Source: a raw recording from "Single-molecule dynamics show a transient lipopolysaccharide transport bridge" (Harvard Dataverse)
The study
The authors film bacteria (inferred to be live Escherichia coli) in which one subunit of the LPS transport machine (LptA, B, C, D or E) carries a dye, to follow single molecules. By general knowledge, these proteins carry LPS from the inner to the outer membrane.

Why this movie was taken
It is one of many recordings made at 0.1 s per frame for tracking spots, here in untreated cells with no stimulus recorded. Yellow to white is labelled LptA, the periplasmic subunit (tag and dye unknown), in TIRF, which lights only the side of each cell next to the coverslip. Blue is cell bodies from one inverted phase-contrast still taken about 15 s earlier and repeated in every frame; it cannot show change and may be offset. 150 frames, 0-15.2 s, from a 400-frame, 41 s recording; 30.7 µm crop, 0.080 µm per pixel. Smoothed, static background subtracted, fixed contrast, no bleach or drift correction. Spots can vanish by bleaching, blinking or leaving the lit zone; some may be dye on the glass.

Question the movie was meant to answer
How do single labelled LptA molecules behave over time in untreated cells, and do they move or stay in place?

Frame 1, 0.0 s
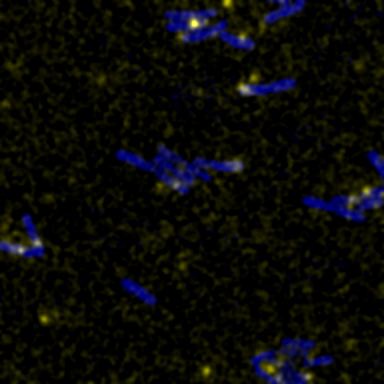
These rod-shaped bacteria, probably *E. coli*, have two membranes, and LptA works in the periplasm between them. From other work, LptB₂FG with LptC extracts LPS from the inner membrane using ATP, LptA forms the bridge across the periplasm, and LptD/E inserts LPS into the outer surface (PMC8727689). A bridging LptA is held at both ends and should barely move. A free LptA should diffuse much faster, probably near a micrometre squared per second, so it could cross much of a cell's width within one 0.1 s frame and blur into haze. Tracking labelled molecules can therefore separate bound from free LptA, and how long a spot stays may bound the bridge's lifetime, although bleaching also ends tracks.

At the start, detectable LptA is sparse but present in most groups of cells. One cell in the upper cluster carries the brightest compact spot, which suggests a molecule, or several close together, moving little during the exposure. Weaker compact signals mark both rods of the V, the lower clump and a wedge-shaped clump cut off by the field's edge. Softer signal sits at the end of the isolated rod below the upper cluster and at the outer tip of the central clump, where LptA may be moving or out of focus. The lone rod below the central clump shows none, probably because few molecules are labelled or lit. Several spots lie away from any cell and are probably dye on the glass. One frame cannot yet show who moves.

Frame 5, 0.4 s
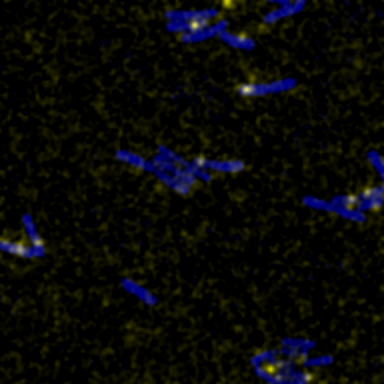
Some labelled LptA is already behaving as if it is held. The compact spot in the upper cluster keeps its position over five frames, as does the spot near the lower end of the upright rod in the V-shaped pair. Freely diffusing LptA at 1 µm² per second would typically wander over a micrometre in 0.4 s, so these molecules are probably tethered, perhaps within bridges, although binding to one membrane partner or dye stuck beneath the cell would look similar. The upper spot dims at the end without shifting, which by itself does not mean release.

LptA at the end of the isolated rod alternates between soft and sharp but stays there, so my earlier suggestion that it was moving now looks weaker. In the central clump, the outer-tip signal fades while a spot appears at the same rod's inner end, over 2 µm away, too far to link confidently as one molecule. Spots away from cells also vanish or flash briefly, so disappearance alone cannot measure unbinding.

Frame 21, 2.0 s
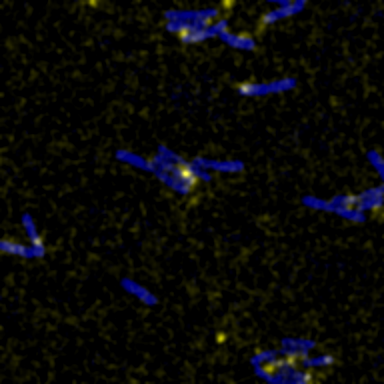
LptA now shows a wide range of dwell times. The molecule near the lower end of the upright rod in the V keeps its site through 2.0 s, despite flickering, and so does one in the lower clump. Both are probably tethered, though stuck dye would also stay: a spot off the cells near the top persists equally well. In the upper cluster the original compact spot is already lost by 0.6 s, giving way to faint, spread signal, and another appears about 1 µm away at 1.5 s, possibly in a neighbouring rod, so I would not link them.

On the outer rod of the central clump, a spot holds at the inner end from 0.4 to 0.8 s, and the outer tip lights up before it goes. Both ends, about 3 µm apart, are lit in the same frame at 0.8 s, so these are two molecules rather than one shuttling LptA. In the isolated rod, LptA at the end stays put while a second signal comes and goes 0.6–0.9 µm farther in from 1.1 s, not always at the same place. That suggests a second, loosely held molecule or several brief visitors. The bright spot within the central clump at 2.0 s may be a newly captured molecule or a dye switching on.

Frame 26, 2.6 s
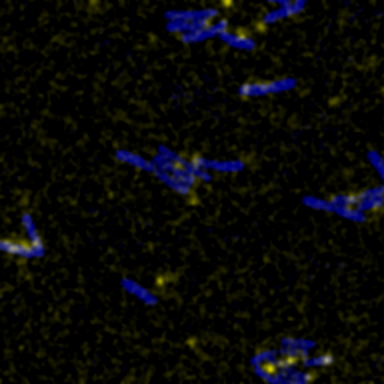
Some LptA molecules keep their sites while others disappear, so dwell times keep diverging. In the central clump, the bright molecule shifts only about 0.3 µm, dims and recovers, then is gone by 2.4 s. This fits brief confinement, perhaps LptA touching one membrane partner without staying bridged, but a blinking dye would look the same. The upright rod of the V keeps its held LptA, dimmer by 2.6 s but still lit at the same site. Signal in the adjoining rod strengthens and spreads at the same time. LptA cannot simply pass between two cells' periplasms, so that is probably another molecule.

In the isolated rod, weak LptA signal extends from the end toward mid-cell by 2.6 s, consistent with limited movement or a second molecule. The lower clump still holds several stationary spots, the best candidates for bound LptA. A bright off-cell spot vanishes abruptly after 2.4 s, showing that signal can end without any bridge breaking.

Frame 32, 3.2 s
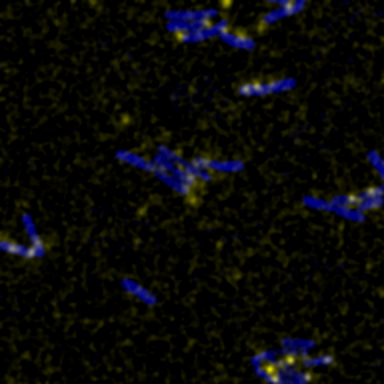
LptA in the lower clump is still the clearest candidate for a bound population: its two brightest spots hold their sites through all seven frames, so they have not visibly exchanged with mobile LptA. Near the lower end of the upright rod in the V, LptA stays at its site and flickers, weakest at 2.6–2.8 s and brightest at 2.9–3.1 s. Because the position does not change, a flickering tethered dye fits best, although another LptA docking briefly at or near the same site could add to the signal.

In the isolated rod, LptA brightens about 0.8 µm inward from the end at 3.0–3.1 s, and both sites are visible together at 3.2 s. That favours two molecules over one hopping. The lower end of the central clump shows a broad, soft signal at 2.9 s that mostly fades by the next frame, as expected if unbound LptA blurs during the exposure, although brief out-of-focus light could look similar. The lone rod stays dark.

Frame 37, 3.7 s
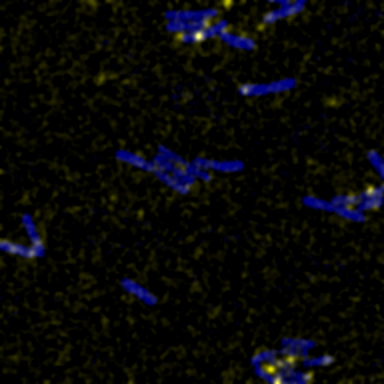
LptA in the central clump makes only brief stops here, unlike the long-held molecules elsewhere. Soft signal at 3.3 s gives way at 3.4 s to two compact spots, one among the packed rods and one at the inner end of the outer rod. The first spreads and dims by 3.5 s; the second holds for about 0.2 s, fades at 3.6 s and is gone at 3.7 s. This fits LptA slowing at a membrane partner without forming a lasting bridge, though blinking or leaving the lit zone could produce the same sequence.

In the isolated rod, the inner LptA vanishes after 3.3 s while the one at the end stays, further supporting two molecules. In the upper cluster, one spot holds from 3.3 to 3.5 s, then another brightens about 1.2 µm away. Both are visible at 3.6 s, probably in neighbouring rods, so this looks like two molecules rather than one jump. The lower clump's brightest LptA stays put, so the apparently bound population persists.

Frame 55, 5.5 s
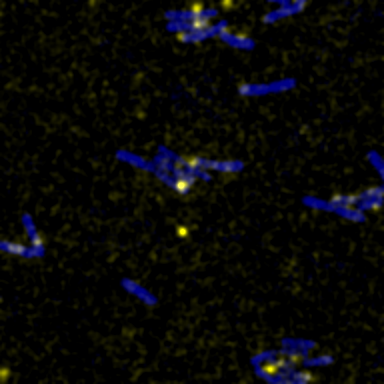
LptA reappears in the central clump and one molecule stays. The packed rods show little signal until 4.3 s. Soft signal at the clump's lower end at 4.6 s then becomes a bright, compact spot by 4.9 s that holds its site through 5.5 s. This is what capture of a diffusing LptA would look like, perhaps at a partner in either membrane. But an equally sharp spot appears off the cells by 5.2 s and also holds, so dye landing on the glass could mimic capture. A second LptA lies about 1 µm from the first at 5.2 s and is gone at 5.5 s, when signal appears about 1.2 µm further on. Linking these would be a guess. On the outer rod, a dim LptA also takes up a steady site from 4.9 s.

The upper cluster gains LptA too: signal rises at 4.9 s, shows as two bright spots about 0.6 µm apart by 5.1 s, and from 5.3 s one site stays lit. In the isolated rod, LptA returns at 4.6–4.9 s about 1.5 µm from the end, some 0.7 µm beyond its earlier inner position, so this is not simply the same site relit. The lower clump's brightest LptA persists, but one neighbour is lost at 4.2 s and another fades after 5.2 s, so that population is not uniformly stable or bleach-resistant.

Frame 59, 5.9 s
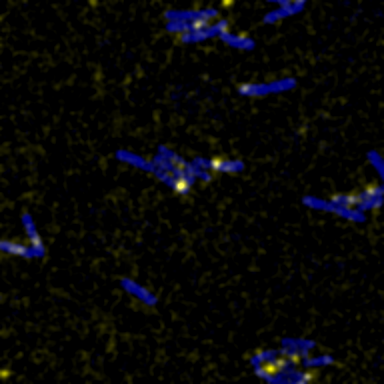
LptA on the outer rod of the central clump shows held and mobile behaviour side by side. The dim molecule that took up a site there at 4.9 s stays put. Next to it, a brighter signal appears at 5.6 s as the inner-end signal, about 2.3 µm away, fades; that is too far for a confident link across one frame. The brighter spot looks elongated with a tail at 5.6–5.7 s because the two lie close together. They separate by 5.8 s, as the brighter one moves inward, reaching about 0.5 µm from its 5.6 s position by 5.9 s in steps of 0.15–0.35 µm per frame. That is roughly 0.2 µm² per second, above the 0.01–0.1 µm² per second usually measured for bacterial membrane proteins (PMC3485324) but slower than expected of free LptA. This LptA is therefore probably not fixed in one bridge and could be riding on a mobile inner-membrane complex, although several blinking molecules remain possible.

At the clump's lower end, LptA holds its site for at least 1 s, which strengthens the case for capture. The comparable off-cell spot dims at 5.6 s and vanishes, but its loss does not rule out dye on glass. The upper cluster loses two spots while its central site stays lit, and the lower clump's brightest LptA persists.

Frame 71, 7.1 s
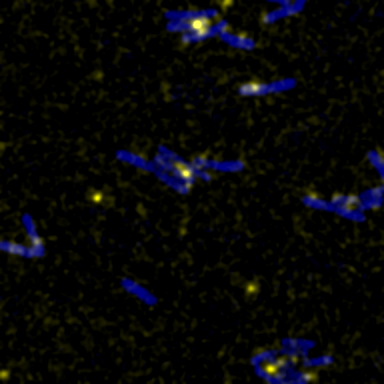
LptA in the upper cluster is held, and its site probably gains a second molecule. The site has been lit since 5.3 s; after a dip at 5.9 s it brightens sharply at 6.0–6.2 s without changing place and stays bright through 7.1 s. A second LptA joining it, a dye recovering or a move toward the glass could explain the step, while the unchanged position argues for a bridge or a fixed membrane partner.

In the central clump, the LptA held at the lower end is gone by 6.1 s, so that apparent capture lasted little over 1 s. On its outer rod, the brighter LptA keeps moving inward until 6.1 s, some 0.8 µm from where it appeared, then fades, while the dim one holds its site until 6.5 s, a stay of about 1.6 s. A bright, slightly elongated signal at 7.1 s, about 1 µm from the lost lower-end molecule, may be a new arrival.

In the isolated rod, LptA reappears inward at 6.5 s and is brightest there at 7.1 s, near its 3.0 s position but about 0.7 µm from where it sat at 4.9 s. Only some of these returns can therefore be one blinking molecule or reused site. In the wedge-shaped clump, a second LptA spot switches on by 6.3 s and holds, beside one held since 5.1 s. Off-cell spots also switch on and stay, so sudden brightening alone cannot prove capture.

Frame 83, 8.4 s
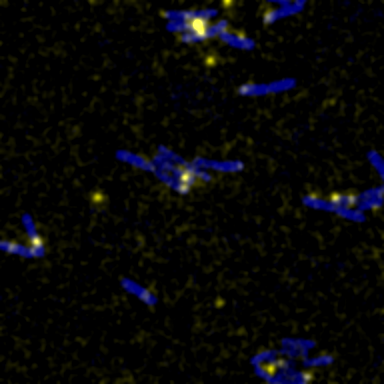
LptA in the upper cluster stays captured: its site remains bright throughout, extending the stay to about 3 s. By 8.4 s the signal is clearly elongated, so at least two LptA molecules probably sit within a few hundred nanometres, and brightness there no longer reports one molecule.

In the V, LptA near the lower end of the upright rod, weakest at 6.7–7.3 s, roughly doubles in brightness by 7.5 s at the same site and holds to 8.4 s. The site does not go dark first, so a second labelled LptA docking beside the first, or a dark dye there recovering, fits better than loss and recapture.

In the central clump, LptA is dim and spread out until 7.8 s, then compact from 7.9–8.0 s about 0.3 µm from the 7.1 s position. That fits a mobile molecule becoming confined, though a second dye could replace the first. On the outer rod, soft signal changes place and reaches the tip, more like mobile LptA.

In the isolated rod, inner LptA shifts by 0.2–0.3 µm from frame to frame before it is lost by 8.0 s, while the end signal stays. That wandering is more than the held spots show, so this molecule was confined rather than fixed. The lone rod's faint signal at 8.4 s is too brief to interpret.

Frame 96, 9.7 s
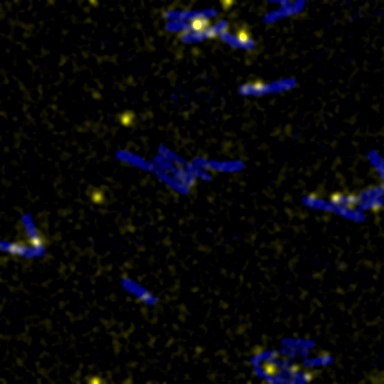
LptA in the central clump seems to pass from confined to mobile. The molecule compact since 7.9–8.0 s keeps its site through 8.8 s; at 8.9 s the signal lies about 0.7 µm away and is softer, at 9.0 s it is dim and elongated, and from 9.1 s only haze remains. Displacement and spreading before loss fit release from a membrane partner better than simple bleaching, although two more dyes lighting briefly could mimic it. A weak spot at the clump's lower end at 9.4–9.5 s is gone by 9.7 s, too brief to count as recapture.

LptA remains held in the upper cluster, now for over 4 s, and at the V's upright rod. The upper site is rounder from 8.6 s, just as a separate spot appears about 1 µm away, holds for 0.3 s and vanishes. One of two neighbouring molecules may have slipped away and paused there, or gone dark as another lit. On the adjacent rod, a faint signal sharpens strongly at 9.5–9.7 s.

In the isolated rod, LptA returns about 1.2 µm inward and drifts some 0.3 µm back toward the end by 9.6 s while the end signal stays, so it is confined to a region rather than locked to one reused site. The lone rod's faint signal recurs throughout, so it now looks like slowly moving or held LptA.

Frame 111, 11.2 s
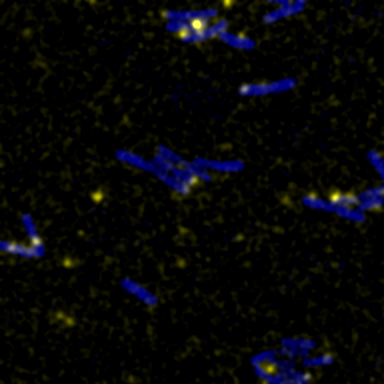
LptA on the central clump's outer rod again behaves as mobile: a compact signal near the inner part at 9.8–10.0 s lies about 1 µm outward at 10.2 s, then wavers by about 0.5 µm, softens and is gone after 10.4 s. Diffusion at roughly 1–2 µm² per second could cover that distance, though off-cell spots also change place this fast, so two blinking dyes remain possible. In the packed rods, a spot at 10.7 s is bright for a single frame, while weaker signal near the lower end shows at 10.3–10.4 s and recurs at 11.0–11.2 s within about 0.1 µm of the same place, perhaps LptA revisiting a binding site.

By contrast, LptA stays held in the upper cluster, now for nearly 6 s, and at the V's upright rod. On the rod adjoining that cluster, LptA holds its site through 10.7 s, then abruptly drops to weak residual signal; no spreading is visible, so bleaching and release are indistinguishable. The lone rod's signal ended abruptly at 9.8 s after about 1.5 s, again as a held molecule that bleaches or lets go would do.

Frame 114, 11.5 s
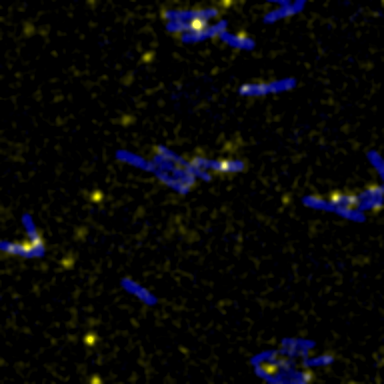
LptA on the central clump's outer rod shows what may be a capture: no clear signal until 11.3 s, a soft signal at 11.4 s, then a compact spot by 11.5 s at nearly the same place. A mobile molecule slowing at a membrane partner would sharpen like this, but so would a dye switching on partway through an exposure. Two spots off the cells appear by 11.3 s and hold just as sharply, so one bright frame cannot establish binding.

In the V, LptA brightens on the rod adjoining the upright one, from soft at 11.4 s to compact at 11.5 s. The upright rod's LptA stays lit about 0.8 µm away, so this is a second molecule rather than a move.

In the upper cluster, the long-held LptA persists while the residual signal beside it fades by 11.4 s without visibly moving, again leaving bleaching or release open. At the central clump's lower end, weak signal drops out, returns at 11.4 s and fades, as blinking or repeated brief binding would.

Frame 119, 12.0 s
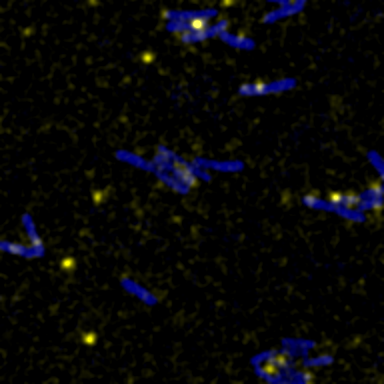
LptA in the central clump makes only short stops in this interval. On the outer rod, the candidate capture holds its site for about 0.3 s, then dims almost in place from 11.8 s and is gone by 12.0 s. So if it was captured, it did not settle into a lasting bridge, though bleaching would look the same. In the packed rods, LptA appears at 11.7 s, is brightest at 11.8 s, and by 12.0 s only soft, elongated signal reaches toward the lower end. That suggests release from a membrane partner, but weak signal was already at the lower end at 11.8 s, so a second molecule may contribute.

The V's adjoining rod had its compact spot only at 11.5 s; it softens at once and fades, giving no evidence of stable binding. In the isolated rod, LptA returns to the inner region at 11.6 s, about 1.1 µm from the end, and this time keeps its place through 12.0 s instead of wandering, as if newly captured.

In the lower clump, a second signal shifts about 0.8 µm between 11.8 and 12.0 s beside the brightest, stationary LptA, consistent with mobile and held molecules side by side. The upper cluster's LptA stays held.

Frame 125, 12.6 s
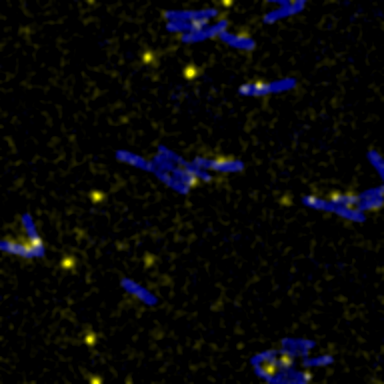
LptA in the upper cluster finally leaves its long-held state, or its dyes go dark. It is bright at the same site through 12.4 s, about half as bright at 12.5 s, and only weak signal remains at 12.6 s. The site had stayed lit for about 7 s, from 5.3 s, too long for free diffusion, so LptA there was probably tethered. The stepwise fall fits the two molecules suspected at this site going within 0.2 s of each other. The loss occurs without visible displacement, so bleaching and bridge release remain equally possible. Blinking is also possible, since too little time has passed to exclude recovery.

On the central clump's outer rod, LptA signal appears at the tip at 12.2 s, stretches inward at 12.3 s, then stays roughly 1.7 µm inward, still soft and elongated. This fits mobile LptA slowing near a membrane partner, although two molecules could produce it. LptA also reappears near the clump's lower end and holds from 12.4 s, within about 0.1 µm of the brief signals at 11.0–11.4 s, adding to the case for a reused binding site there.

In the V, LptA brightens at the upright rod's old site while signal spreads along the adjoining rod.

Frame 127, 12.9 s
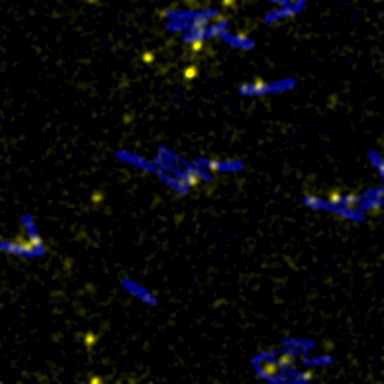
LptA on the central clump's outer rod goes from mobile to confined. Its soft, elongated signal thins to haze at 12.8 s, then condenses by 12.9 s into a compact spot about 0.6-0.7 µm farther inward. If this is one molecule, it diffused and then slowed, probably at a membrane partner. One sharp frame cannot establish binding, and a second dye switching on would look the same. At the clump's lower end, LptA holds its site for about 0.5 s.

In the upper cluster, the long-held LptA does not recover. A bright spot at 12.9 s lies over 1.5 µm away, just outside the lowest rod, so it is probably another molecule or dye on the glass. Off the cells, a spot beside the V fades through one dim frame to near nothing without moving, much as the cluster's LptA did, so that time course cannot distinguish release from bleaching.

In the V, LptA on the adjoining rod sharpens at 12.8 s, then softens, while the upright rod's stays but dims.

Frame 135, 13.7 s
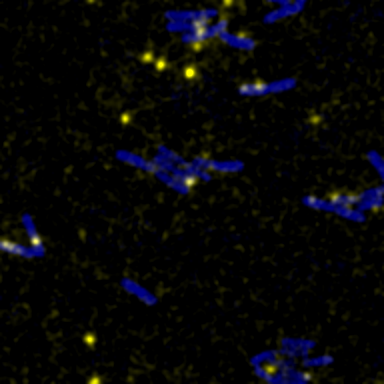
LptA at the central clump's lower end is now the clearest held molecule there: it keeps its site, within about 0.2-0.3 µm, from 12.4 to 13.7 s. This fits engagement with a membrane partner, though a spot off the cells also switches on at 13.0 s and holds. On the outer rod, the spot I read as confined at 12.9 s softens at once and is gone by 13.2 s, so at most it paused. LptA among the packed rods is compact only at 13.2 s.

In the V, LptA signal on the adjoining rod shifts almost 2 µm away from the junction by 13.7 s, staying elongated. That suits one mobile molecule, although two could produce it. The upright rod's LptA stays put.

In the upper cluster, LptA sharpens by 13.3-13.4 s, about 1 µm from the spot outside it, then softens; this may be brief binding or blinking. The lower clump keeps its brightest LptA but loses a neighbour.

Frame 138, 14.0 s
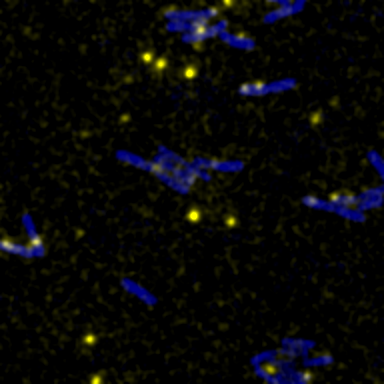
LptA at the central clump's lower end leaves its held state, or its dye goes dark. It stays compact at one site through 13.9 s, then only weak, soft signal remains at 14.0 s, ending a stay of about 1.5 s. That is too long for free diffusion, so it was probably tethered to a membrane partner, but the loss falls within a single frame, and release, blinking and bleaching all fit. The two bright spots now below the clump do not show where it went: they lie outside the cells, and one was already faintly visible while this LptA was still bright. Elsewhere in the clump, soft signals come and go without settling.

In the isolated rod, LptA occupies the end and inner sites together in all four frames, the best support yet for two separately held molecules. In the upper cluster, elongated LptA signal condenses by 13.9–14.0 s, consistent with a molecule slowing or one of two neighbours going dark. The V's upright rod and the lower clump keep their held LptA.

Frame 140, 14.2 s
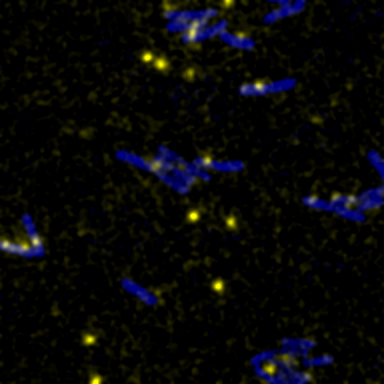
LptA in the upper cluster does not settle as I suggested: its compact signal at 14.0-14.1 s stretches by 14.2 s across adjacent rods, toward the lowest one. LptA cannot pass between separate periplasms, so two molecules in neighbouring cells now seem likelier than one slowing and escaping, although the offset of the cell outline leaves some doubt.

In the V, LptA signal on the adjoining rod resolves into two sites about 1.7 µm apart by 14.2 s. This weakens my reading of one molecule travelling along that rod, while the upright rod's LptA stays held.

LptA in the lower clump gains a compact neighbour at 14.1 s, which is already soft at 14.2 s beside the stationary one. That fits a brief encounter with a membrane partner, or blinking. On the central clump's outer rod, LptA sharpens near the inner end only at 14.2 s, too recently to call capture. The isolated rod keeps both sites occupied, but its end signal dims without moving.

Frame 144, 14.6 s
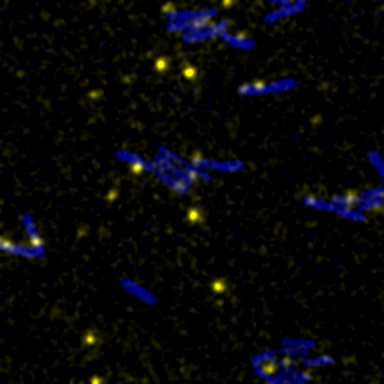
LptA in the wedge-shaped clump ends the longest stay so far that has both a visible start and end: a spot at the edge of its rods, lit since 5.1 s and strongly from about 7.5 s, weakens and is lost by 14.4 s without leaving its site. About 9 s is far too long for free diffusion, so it was probably tethered, though dye beside the cell would behave alike, and release and bleaching again look the same.

LptA on the central clump's outer rod does not settle: the spot that had sharpened near its inner end at 14.2 s elongates along the rod at 14.3 s and softens at 14.4 s. By 14.6 s only weak signal remains, about 1 µm inward. Spreading before loss fits LptA slipping free of a membrane partner, although a second dye could produce the elongation. On the rod at the clump's opposite side, LptA seems to arrive, weak at 14.5 s and bright at 14.6 s. It lies on the cell's edge and off-cell spots switch on just as fast, so this is not yet capture.

In the V, the adjoining rod loses its site nearer the junction by 14.3 s but keeps the far one, supporting two molecules. The lower clump's neighbour spot is compact again from 14.3 to 14.5 s, longer than the brief encounter I suggested, beside the stationary LptA. The upper cluster's signal breaks up and fades to haze. The isolated rod keeps both held sites.

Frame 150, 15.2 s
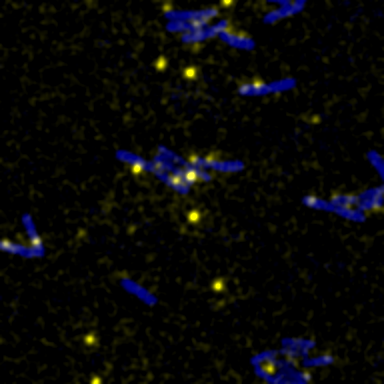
LptA in the central clump shows several stop-and-go behaviours at once. Among the packed rods, a spot appears at 14.7 s, holds, spreads at 14.9 s, then is compact again from 15.0 s about 0.5 µm away. One molecule leaving a membrane partner, diffusing briefly and engaging again would do this, although a second dye could replace the first. About 1.2 µm away, LptA brightens at a site already weakly lit since 14.5 s and stays put through 15.2 s. Brightening in place suggests a molecule settling, a recovering dye or a second arrival.

LptA near the outer rod's inner end is brightest at 14.7–14.8 s, weakens by 15.0 s and recovers by 15.1 s, staying within about 0.4 µm; it lies just beyond the drawn cells, so it may be dye on the glass. On the opposite rod, LptA now holds for about 0.6 s, strengthening the case for capture, but comparably steady off-cell spots leave glass-bound dye possible.

The V and isolated rod each keep two held sites. The lower clump's brightest LptA remains as its neighbour fades, so mobile, briefly paused and long-held LptA seem to coexist without stimulus.

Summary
In other work, LptA forms the periplasmic bridge that carries LPS from the inner-membrane LptB₂FG–LptC to LptD/E in the outer membrane (PMC8727689). Bridging LptA should stay put, while free LptA should roam or blur within a 0.1 s exposure.

LptA here shows very different dwell times. In the upper cluster, one site stayed lit for about 7 s, from 5.3 to 12.4 s, probably with two molecules after it brightened at 6.1 s. A site in the wedge-shaped clump at the field's edge lasted about 9 s, from 5.1 to 14.3 s. The V's upright rod showed LptA at one site almost continuously from 0.0 to 15.2 s, with brightness roughly doubling in place at 7.5 s. The isolated rod held one LptA at its end throughout, while inner LptA stopped briefly 0.6–1.5 µm away before one settled there from 11.6 s to the end.

Stops were shorter in the central clump: about 1 s from 4.9 s, and 1.5 s from 12.4 s. One signal stayed compact from 7.9 to 8.8 s, then shifted, spread and was lost by 9.1 s, as release from a membrane partner would look. The lower clump's brightest spot lasted throughout, but it lies between the drawn rods, so my earlier description of it as bound LptA is less secure.

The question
The movie answers this partly. Many LptA signals stay in place for seconds, stepping only 0.05–0.07 µm between frames, which free diffusion cannot explain. Others probably move. The best case is the central clump's outer rod at 5.6–6.1 s, where one LptA moved about 0.8 µm at roughly 0.2 µm² per second beside a dim one that stayed put; the signals at 12.3–12.9 s and the loss at 8.9–9.0 s also fit mobile LptA, though blinking dyes could mimic each case. Held and mobile states therefore probably coexist without stimulus. The movie cannot show that held LptA is bridging, or give bridge lifetimes, because off-cell spots are equally steady, last just as long (one for about 6 s, one throughout) and vanish just as sharply.

In companion recordings tracked the same way, LptD spots on cells step about 0.06 µm per frame and LptC spots about 0.17 µm; LptA here, at about 0.08 µm, is closer to LptD. This hints that held LptA is fixed at its outer-membrane end or in a complete bridge rather than on free LptC, but LptD tracks were few and labelling density differs.

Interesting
1. LptA repeatedly lights some sites: the V's upright rod, and a spot near the central clump's lower end at 10.3–11.4 s and again from 12.4 s. Other returns are not to one site: the isolated rod's inner stops differ by up to about 0.9 µm, and the two long holds at the central clump's lower end lie about 0.8 µm apart. Reused sites could be long-lived docking complexes that recapture LptA, or one blinking tethered dye. I have low confidence in docking. Two-colour imaging with LptC or LptD, plus blinking measurements on fixed cells, would test it.

2. LptA signal varies between cells: the lone rod is dark except for one faint stay at 8.4–9.8 s, while other cells show several spots. The difference is visible, but uneven labelling or TIRF contact could cause it as easily as differing LptA levels. Total labelled and unlabelled LptA per cell could be compared, using antibody staining and full-depth illumination.

3. Bright off-cell spots rise from fewer than one per frame in the first 4 s to about six in the last 1.5 s, while mean signal on the cells barely changes. They could be free dye landing or recovering, or LptA leaked or shed in vesicles. I favour dye and have low confidence in shedding. Cell-free dye, unlabelled-strain and membrane-stain controls would separate these.

